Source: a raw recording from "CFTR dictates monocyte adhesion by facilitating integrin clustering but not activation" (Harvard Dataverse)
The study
The authors ask how the chloride channel CFTR, mutated in cystic fibrosis, affects monocyte adhesion and the integrins involved. Flow-chamber recordings were made on three days, with or without the chemokine CCL2 and with 0, 10 or 50 µM CFTR inhibitor.

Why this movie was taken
It is one of several fields recorded with CCL2 and 10 µM inhibitor (compound and treatment timing not recorded); 'Rolling' names the assay, not what each cell does. The monocytes' source is not recorded for this assay; other folders use human blood monocytes. The paper describes a chamber coated with P-selectin and ICAM-1. Greyscale is transmitted light with DIC-like relief; nothing is labelled, so integrins cannot be seen. The dark band at the top appears to be the channel wall. Flow runs right to left (inferred from motion); shear stress is unknown. Single field, 512 x 512 px, about 0.97 µm per pixel (inferred). 200 frames, every third of 600, 0.3 s apart, 0 to 59.7 s, timed from the authors' sheets. Contrast is fixed, without registration or shading correction. Time since perfusion began is unknown, no addition during the movie is recorded, and cell density differs between fields.

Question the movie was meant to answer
How do monocytes given CCL2 and 10 µM CFTR inhibitor behave on the coated surface under flow: do they pass, roll, arrest or detach, and does this change over the minute?

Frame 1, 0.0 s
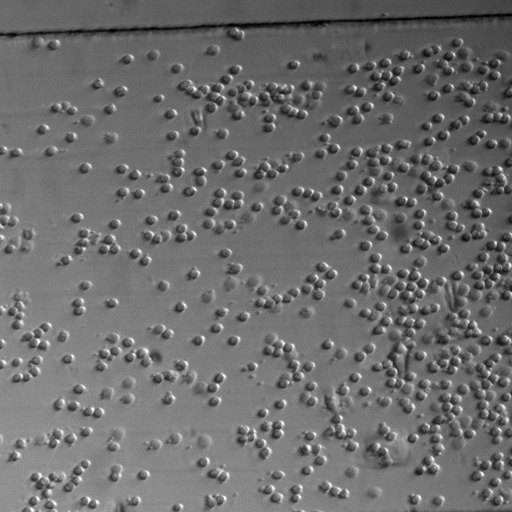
Monocytes are meeting an artificial vessel wall, probably coated, as in the paper, with P-selectin and ICAM-1. In blood vessels, selectins catch flowing monocytes through PSGL-1 with short-lived bonds, so cells roll. Chemokine signalling, here CCL2 (classically via CCR2), both activates β2 integrins such as LFA-1 and Mac-1 and gathers them into clusters. They then grip ICAM-1 and stop the cell; the β1 integrin VLA-4 would need VCAM-1, which is not described in this coating. In other work, monocytes lacking the chloride channel CFTR clustered their integrins poorly although activation was normal, and so adhered less [PMC13685610]. The experiment asks how CFTR affects this arrest step, here with 10 µM inhibitor present.

The surface already carries more than 400 monocytes, so capture probably began before recording. Most are sharply focused, round and about 10 µm across, with few clearly flattened, so they look loaded onto the wall but not spread. They are densest upstream and often form short chains and clumps, which could reflect secondary capture, where attached leukocytes snare passing ones, or simple settling and aggregation. Paler, low-relief cells may be flatter, or may lie at another depth; tiny granules beside some cells may be platelets or debris. One still frame cannot separate rolling from arrest, or settled from bound: displacement over the coming seconds must decide.

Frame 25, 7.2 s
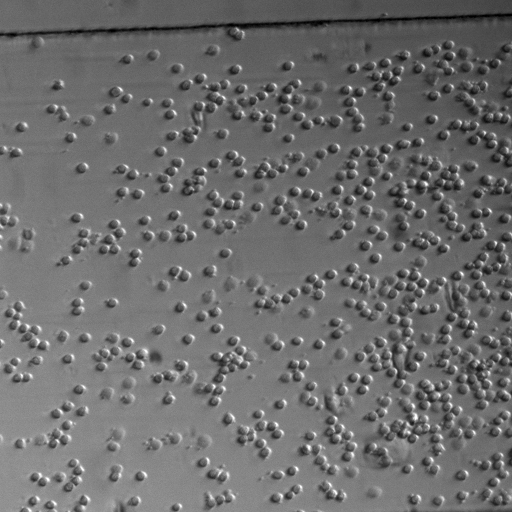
The monocytes split into a held majority and a rolling minority. About three quarters of the cells that can be followed shift less than about 1.5 µm in 7 s, fitting integrin arrest on ICAM-1, though these bonds are unseen and selectin or nonspecific sticking could also hold a cell. Roughly one in eight creeps downstream at about 1 to 6 µm/s, far slower than free flow should carry it, so bonds are probably forming at each cell's leading edge and breaking at its trailing edge, as expected of P-selectin and PSGL-1. The two kinds lie side by side.

A tight clump of about ten cells travels through its neighbours at about 25 µm/s, still together; being taller, it probably feels more drag per wall contact. Cells entering upstream roughly replace those moving on, so the surface turns over with little net gain.

Many paler cells also hold still, so they are not in suspension. They are probably flattened, firmly attached monocytes, or cells stuck at another depth. Without an uninhibited field, none of this can be credited to CFTR.

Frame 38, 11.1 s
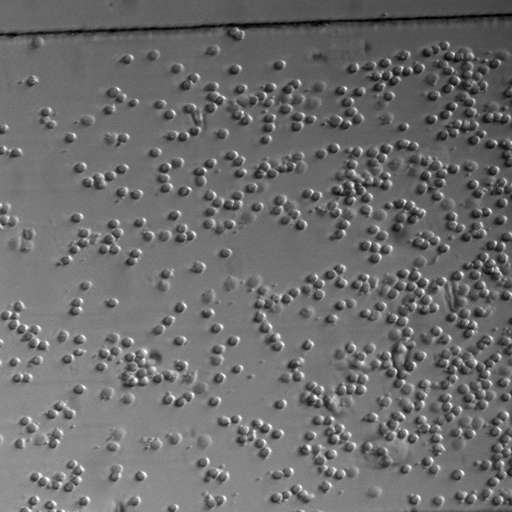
Collisions with neighbours now seem to shape how monocytes move, alongside their bonds to the wall. Several aggregates, not one, travel at roughly 20 to 30 µm/s, while most moving single cells still cover only a few µm each second. Their progress is uneven, which refines my earlier picture of steady passage. The clump followed earlier slows as it reaches monocytes that keep their place. Another, in the crowded upstream half, moves at about 20 µm/s and then nearly stalls among other cells for the last second or so. Contact, lubrication and perhaps cell-to-cell bonds probably brake them; integrin arrest is possible but too brief to call. A looser, slightly blurred aggregate instead passes a stationary elongated body without being caught, probably partly over it.

Many single monocytes, round or pale, have not moved, and the struck neighbours mostly stay put, so their attachment withstands these collisions. Arrivals still roughly balance departures, without clear accumulation.

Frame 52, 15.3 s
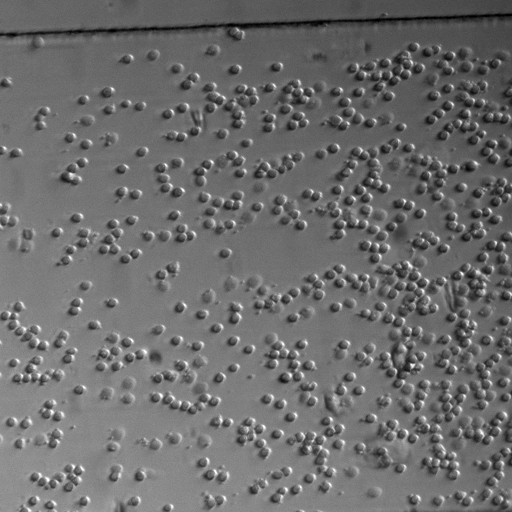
The monocyte clumps turn out to be only loosely held together. The downstream clump that had slowed among held neighbours loosens over about two seconds: it is no longer a compact mass by 13 s, and some of its members appear to carry on at roughly 20 µm/s and join a chain further downstream. Monocytes it rolled against still sit where they were, so wall attachment resists better than the cell-to-cell contacts, which are probably weak adhesions or simple crowding. The aggregate that had stalled in the crowded upstream half has also come apart.

The wall can still stop an aggregate: a tight, granular one moves at roughly 30 µm/s, then lodges against the upstream side of a fixed elongated body and barely shifts for two seconds. Obstruction explains this without invoking integrin activation. I earlier saw a looser aggregate slip past such a body, so capture probably depends on height and path.

Many round and pale single cells have still not moved, and others keep creeping, with no obvious shift toward arrest.

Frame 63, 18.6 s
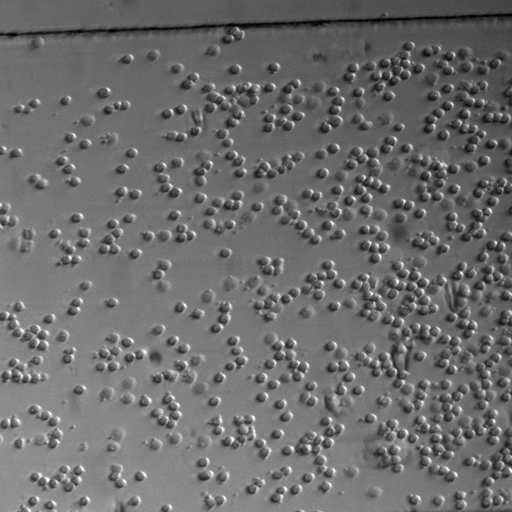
Obstacles delay monocyte aggregates rather than capture them. The aggregate lodged against the elongated body gets past it between about 15.3 and 16.5 s, probably by being pushed over it, since it overlaps the body on the way. The body stays in place, bare again. The cells then loosen beside monocytes just downstream and hardly move for the last second, so my earlier statement that the wall had stopped this aggregate needs correcting: it was a pause of a few seconds.

Another blurred aggregate skims over attached cells at roughly 90 µm/s, then comes into focus on the open wall and slows to about 20 µm/s. Cells carried higher meet faster fluid and make no wall bonds; near the surface, hydrodynamic drag and perhaps selectin bonds slow them. Whether it goes on to arrest cannot be judged yet.

Many single round and pale monocytes still have not moved, fitting firm adhesion, while others creep past them.

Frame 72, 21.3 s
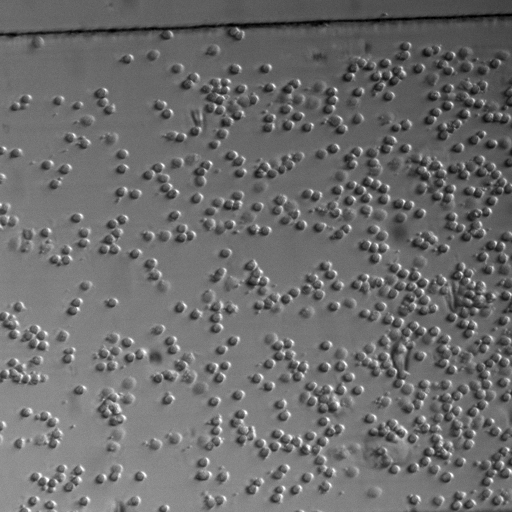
Monocyte aggregates keep arriving and colliding with the fixed bodies on the wall, while the single-cell population stays divided between held and creeping cells. In the crowded upstream part, a compact group of about ten monocytes comes in at roughly 25 µm/s and reaches the upstream side of an elongated body only in the last fraction of a second, so lodging cannot yet be told from passing contact. A smaller aggregate appears over another body within 0.6 s. That is too quick for creeping cells, so it was probably carried above the surface.

Downstream, an aggregate that has been crossing open wall at about 20 µm/s slows on meeting pale monocytes, which hold their places. As in earlier collisions, contact explains the braking without requiring new integrin activation.

Many round and pale single cells remain where they were, consistent with firm adhesion, and there is still no clear shift toward arrest or detachment.

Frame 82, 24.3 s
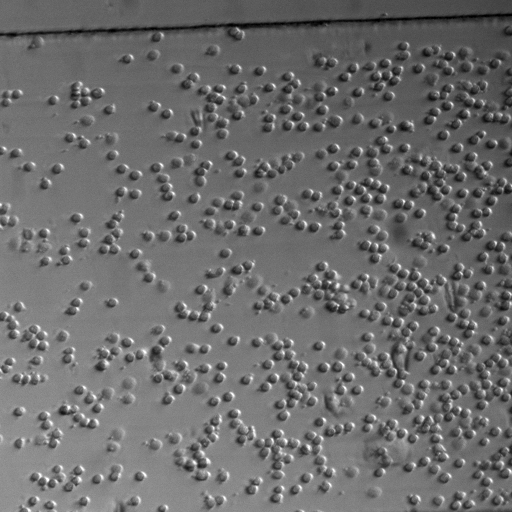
The wall keeps slowing monocyte aggregates without holding them. The compact group seen reaching an elongated body has left it bare within about a second. What is probably the same group then travels at roughly 40 µm/s and slows to under 20 µm/s as it piles onto a resident chain, so lodging can be ruled out there. The smaller aggregate also clears its body, advances at roughly 10 µm/s and loosens among its neighbours. Further downstream, the aggregate that slowed at the pale monocytes spreads into loose cells beyond them, again suggesting weak cohesion.

A blurred aggregate crosses another chain and comes into focus past it, averaging about 50 µm/s in uneven bursts. Part of that chain remains but is rearranged, so not every monocyte in a chain is anchored equally firmly.

Many isolated round and pale monocytes still hold position while others creep at a few µm/s. Traffic has changed more than adhesion, with no clear shift toward arrest.

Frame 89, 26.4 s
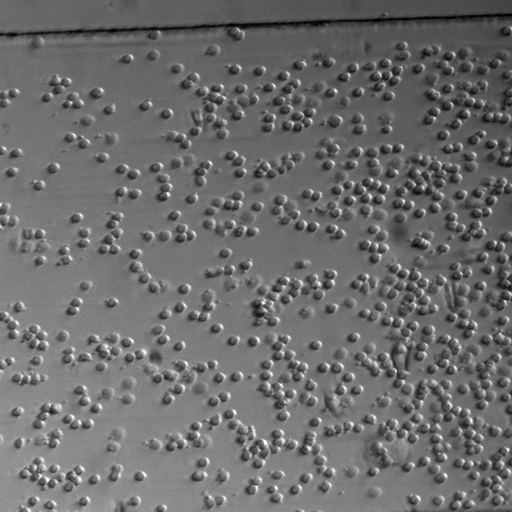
The large monocyte aggregate that piled onto a resident chain now rides through it in a burst, then brakes hard. It blurs and advances at roughly 100 µm/s around 24.6 to 24.9 s, probably lifting over chain cells into faster fluid. It then comes back into focus against monocytes at the chain's downstream end and slows to about 8 µm/s. Cells remain crowded together there, so contact and perhaps renewed selectin bonds are slowing it; arrest is not shown. Chain members shift downstream too, meaning that some were not firmly anchored.

Near the far downstream edge, a smaller group opens into loose cells while creeping, again fitting weak cohesion. On open wall, a round monocyte creeping at about 6 µm/s is overtaken by a passing cell at 24.3 s. Both smear at 24.6 s, and by 24.9 s one cell is back in focus about 20 µm downstream, again moving at only a few µm/s. The collision probably broke the creeper's bonds, and it or the newcomer was recaptured at once. A long smear upstream at 26.4 s is probably unattached cells passing fast.

Many isolated round and pale monocytes still hold position, with no clear shift toward arrest, but the wall now carries about a tenth more cells than at the start.

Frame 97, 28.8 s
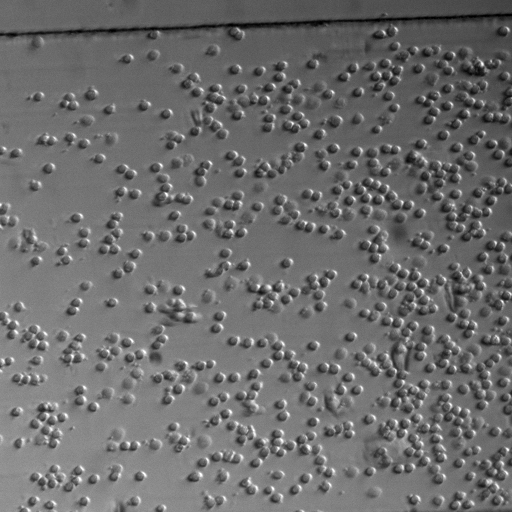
The braking reported at 26.4 s was another pause, not arrest. The large monocyte aggregate works free of the chain and crosses the gap at roughly 25 to 30 µm/s, then presses onto the next few cells at about 27.9 to 28.5 s. By 28.8 s it smears and jumps ahead at about 75 µm/s, probably riding up into faster fluid. The pale cell beside this collision stays put, but the round ones beneath seem displaced or swept along, and at least one monocyte is left behind on the wall. The aggregate thus seems to exchange members with the wall population, and round cells resist less than pale ones.

A smaller group shows the same contrast: it hesitates over a pale monocyte for about a second, then moves on as a row, leaving that cell exactly where it was. Pale cells are therefore probably better anchored, as flattened, integrin-bound monocytes would be, though neither their shape in depth nor their bonds can be seen.

Elsewhere chains shed creeping cells and a new compact aggregate enters upstream; many isolated cells hold, with no overall shift.

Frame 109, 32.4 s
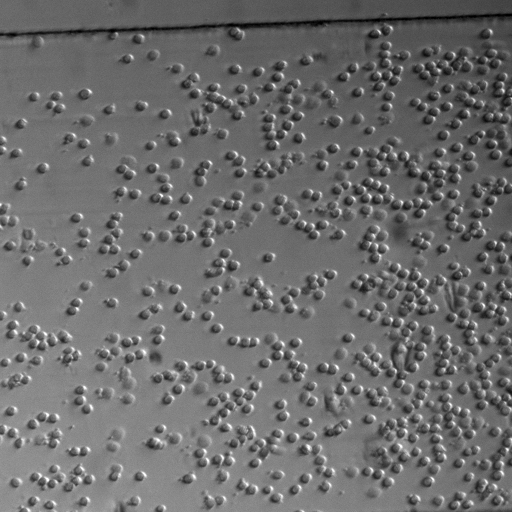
The large monocyte aggregate breaks up partly, brakes once more, and then leaves the wall's grip. As it smears forward at about 80 µm/s, it leaves three or four round monocytes behind, which separate and stay near the wall. By 30.0 to 30.6 s the rest is in focus again and slows to roughly 10 µm/s against a round single cell and a pair just downstream. By 30.9 s it has gone from there within a single 0.3 s step, with only a faint streak ahead of its last place. It was probably carried off at well over 100 µm/s after lifting into faster fluid, although the exit itself is not resolved.

The single cell and the pair remain where they were, so I should qualify my last note: some round monocytes also withstand such collisions, as firm integrin adhesion would allow. Near the shed cells, one round monocyte creeps at about 3 µm/s while its neighbour stays put, so adhesion differs cell by cell. A short row also clears pale cells that hold. Upstream, the newly arrived compact aggregate appears to loosen. The mix of held and moving cells changes little, but the wall layer keeps filling, with roughly 14% more cells than at the start.

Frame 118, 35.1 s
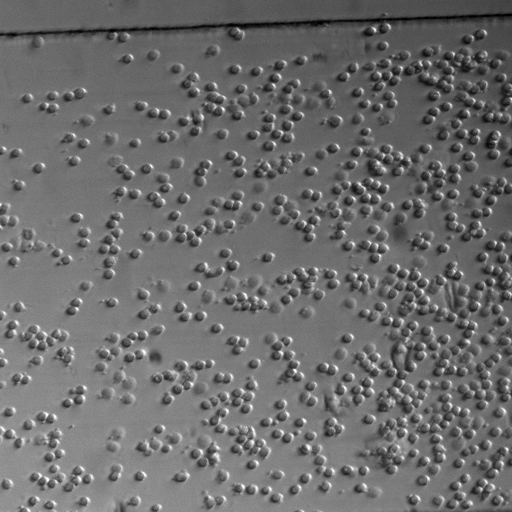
Monocytes in the aggregates keep meeting cells already on the wall and then loosening, so these collisions sort cells by grip. In the crowded part, a compact aggregate advances at about 20 µm/s, hesitates, then smears forward at perhaps 50 to 80 µm/s near 33.6 s. It comes back into focus and merges with a resident chain, while several monocytes remain behind it, either shed or already resident. Just downstream, a clump slides at under 10 µm/s and draws out into a row along the flow. It uncovers pale cells that did not move, supporting their stronger anchorage. A third aggregate focuses at 33.0 s, barely advances for about half a second, then loosens among its neighbours.

Even a short chain is mixed: in a row of three, the two downstream monocytes hold while the third pivots around them by 35.1 s, probably because only its neighbours are firmly attached. Other single cells creep at about 1 to 6 µm/s or hold, with no overall shift.

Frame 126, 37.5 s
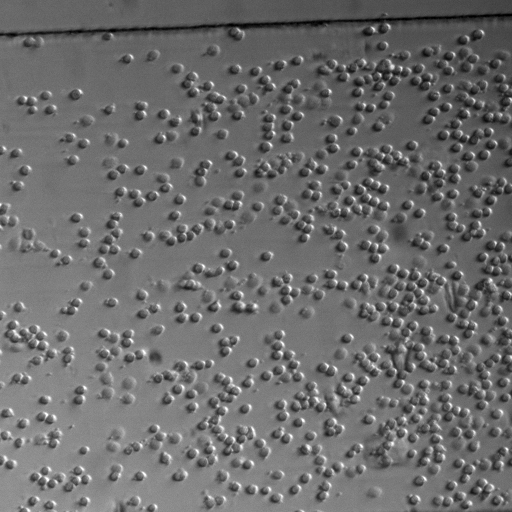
Monocyte aggregates again lift over anchored cells and brake on the far side, which tests how firmly those cells grip the wall. One compact aggregate pauses on a resident chain, then smears forward at roughly 150 µm/s between 36.0 and 36.3 s. It refocuses over pale monocytes and moves on, slowing to about 20 to 25 µm/s downstream. The pale cells reappear in the same places, supporting firm anchorage. The burst probably comes from riding up into faster fluid, and the braking from contact or selectin bonds.

A second aggregate crosses an elongated body between 36.3 and 37.2 s at about 60 µm/s, then loosens among round monocytes just downstream. The body stays fixed. Lower in the crowded half, monocytes that had piled up since about 33 s move on and expose part of a broad pale disc. It is about 45 µm across, four times a monocyte's width, so it may be an unusually spread cell or a flaw in the surface.

Clustering alone does not mean mobility: a tight group of about four monocytes holds throughout, so at least some members are probably well attached. The balance of held and creeping single cells is not visibly changed.

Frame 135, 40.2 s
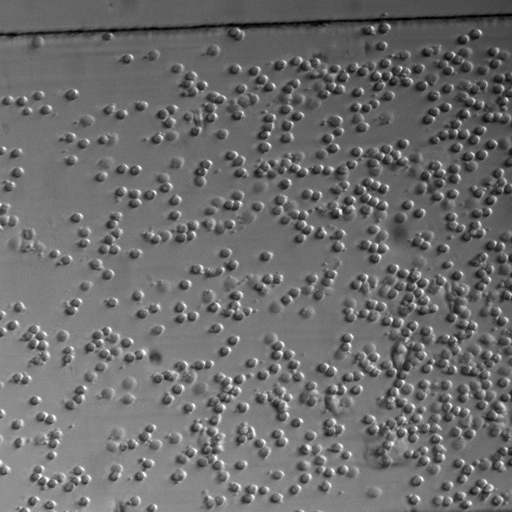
Monocyte collisions now seem to remove individual cells as well as push groups along. In a small trio next to open wall, one round monocyte loses its grip in two steps. It first slides about 10 µm along its neighbours at roughly 8 µm/s up to 38.4 s, then breaks away. A blurred cell reaches the trio from upstream at 38.7 s, two smears lie just downstream of it at 39.0 s, and both are gone by 39.3 s. The other two members keep their places, so the lost cell probably had the weakest wall bonds and was freed by drag with a glancing hit.

At an elongated body, monocytes gather on its upstream side by 38.4 s and press across it around 39.0 to 39.3 s. The loose cells just downstream then jump at about 60 µm/s and almost stop through 40.2 s, too briefly to call arrest; the body stays. Elsewhere a small group moves off after 37.8 s, leaving one monocyte that creeps at about 3 µm/s.

Near the downstream edge, separate monocytes roll at about 1.5 to 5 µm/s without touching, so wall bonds alone can probably set this slow pace. Pale cells mostly hold, with no overall shift.

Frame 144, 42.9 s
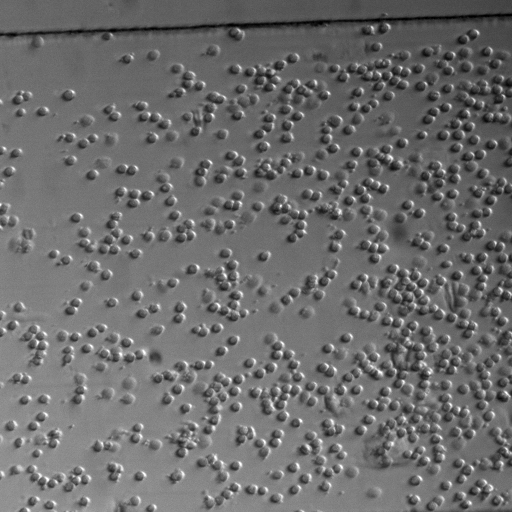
Monocytes are now joining the wall layer as well as leaving it. Between 41.4 and 42.0 s a pair appears just downstream of a round cell that holds its place, then slides on at only about 7 µm/s. No nearby cells could have crept there in 0.6 s, so the pair was probably carried in above the surface and slowed by new selectin bonds. The held cell may have helped snare it (secondary capture), but contact is not resolved. One member of a nearby trio is gone by 42.9 s while the other two hold, so gain and loss occur side by side.

Close by, a small group advances at roughly 25 µm/s until 41.4 s, uncovering a pale monocyte that stays fixed, then nearly stalls on resident cells for over a second. This looks like another contact pause, too short to call arrest. A lower group slides downstream at about 10 µm/s and bunches up. Most isolated round and pale cells hold, with no overall shift.

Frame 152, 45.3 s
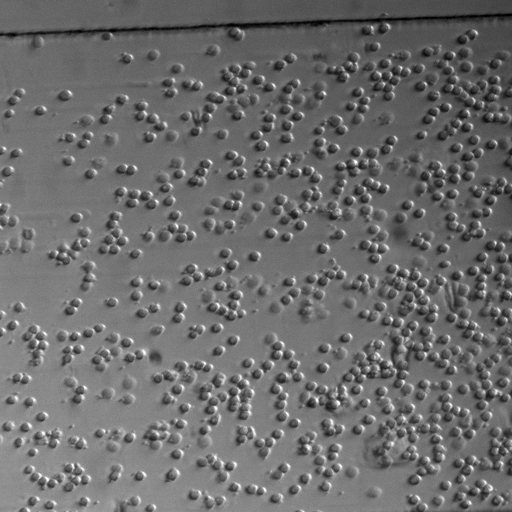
The monocyte wall layer acts as a set of uneven brakes, redistributing cells more than it captures them. One clump opens and advances at about 25 µm/s between 43.2 and 44.4 s. It then hardly moves for the next second, packed across the flow beside other round cells. Several monocytes stand in its wake, some probably shed and some already resident. Another clump draws out into a short row behind a round single cell that keeps its place, so that cell is probably firmly attached.

In the crowded part, monocytes leave one elongated body and press into a group of about ten just downstream, while another aggregate climbs onto a second body by 45.0 s and still covers it. A small group slips off a pale monocyte, which stays exactly where it was. Probably the same group is blurred over the next pale cell at 45.3 s, consistent with lifting over it.

These stalls are too brief to call integrin arrest. Most isolated cells hold or creep as before, with no overall shift.

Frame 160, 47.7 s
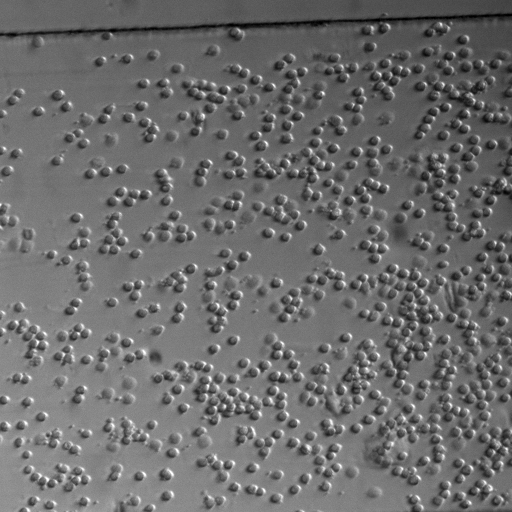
The aggregate covering the second elongated body is released, so obstruction again delayed monocytes without capturing them. It loosens and smears off at roughly 50 to 90 µm/s from about 46.2 s, baring the body, which has not moved. It gathers briefly against a column of resident monocytes, then pushes through and packs into the next chain by 47.4 s, slowing to perhaps 20 µm/s. The packed group mixes arrivals with residents. Several cells of the column remain while others seem swept along, so grip again differs from cell to cell.

The group blurred over a pale monocyte at 45.3 s refocuses just downstream by 45.6 s, supporting the idea that it lifted over. It then creeps at only a few µm/s among residents, consistent with contact and perhaps selectin bonds, while the pale cell stays fixed.

Near the downstream edge, a small clump moves off at roughly 75 µm/s and probably leaves view. Most isolated cells hold or creep as before, with no overall shift toward arrest or detachment.

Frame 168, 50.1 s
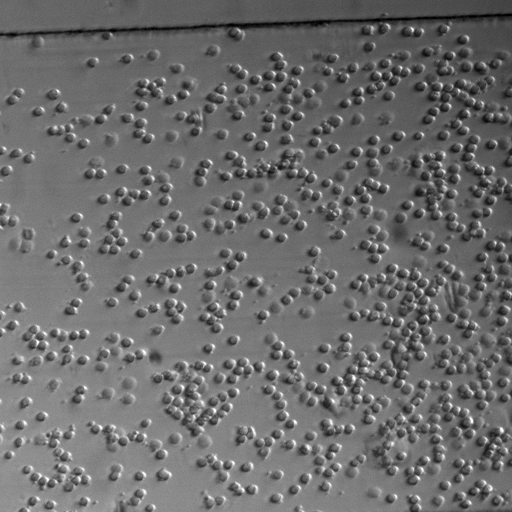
The packed monocyte group again brakes and then yields, so crowding stores cells briefly without arresting them. Its upstream edge barely moves until about 49.2 s while cells bunch at the front. By 49.8 s that edge has advanced at roughly 40 µm/s, and the group now lies piled against other round cells. Resistance from residents and perhaps selectin bonds probably builds until drag on the whole pack overcomes it.

Nearer the channel wall, a chain moves at about 50 µm/s until 48.6 s, then stalls beside resident cells for the remaining 1.5 s, too briefly to call integrin arrest. A compact cluster leaves its place by 48.6 s, uncovering pale monocytes that have not shifted, which again supports their firmer anchorage.

In open space between these groups, one round monocyte holds while its neighbour creeps at about 2 µm/s. With no contact visible, they probably differ in their own wall bonds. There is no overall shift toward arrest or detachment.

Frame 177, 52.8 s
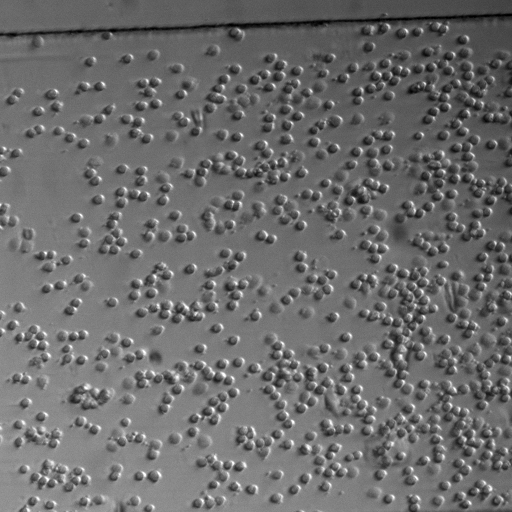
The packed monocyte group yields in steps, shedding members as it goes, which again fits resistance at the wall giving way to drag. Its front barely advances until 51.0 s while its rear closes up. It then slides at roughly 55 µm/s, slows to about 15 µm/s by 51.9 s, smears at 52.2 s and covers about 40 µm in the next 0.6 s. It has probably lifted partly into faster fluid. By 52.8 s a smaller, tight clump lies over the place of a round pair that had held until then; whether the pair resists or is swept along is still hidden.

Several round monocytes remain strung out behind it, some shed and some resident, and uncovered pale cells keep their places. One granular, pale monocyte downstream, fixed until 52.2 s, then shifts about 10 µm, so paleness does not guarantee firm anchorage.

Nearby, a small clump slides into a row of round cells and crowds there. Most isolated cells hold or creep, with no overall shift.

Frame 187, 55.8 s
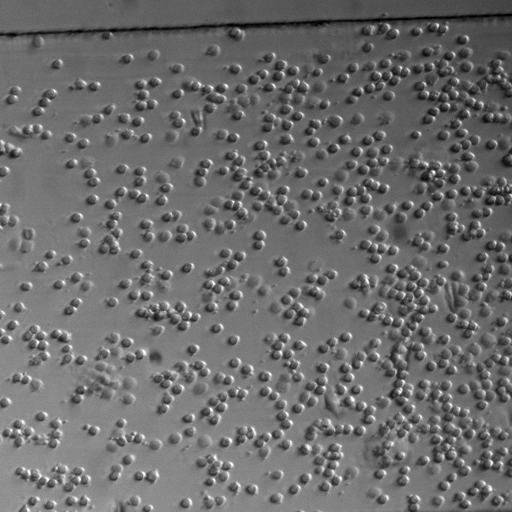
Contact with residents slows the monocyte aggregates only until drag frees them. In the lower chain, a compact group leaves after 53.7 s at roughly 60 to 70 µm/s, shedding or bypassing about five round cells that then hardly move. It piles onto the next row at 54.9 s. By 55.8 s it is blurred over cells further downstream, having moved at perhaps 120 µm/s, consistent with lifting into faster fluid. The clump seen at 52.8 s has gone, and a round pair stands close to where the covered pair was, so that pair probably resisted, although shed cells could have replaced it.

Another aggregate slows from about 50 to 18 µm/s as it merges with residents. Nearby, four or five cells come into focus within 0.6 s, probably delivered from above.

In one isolated pair, the upstream monocyte swings beside its nearly stationary partner by 54.3 s and then holds, probably pivoting on a better-anchored neighbour. Most isolated cells hold or creep, with no overall shift.

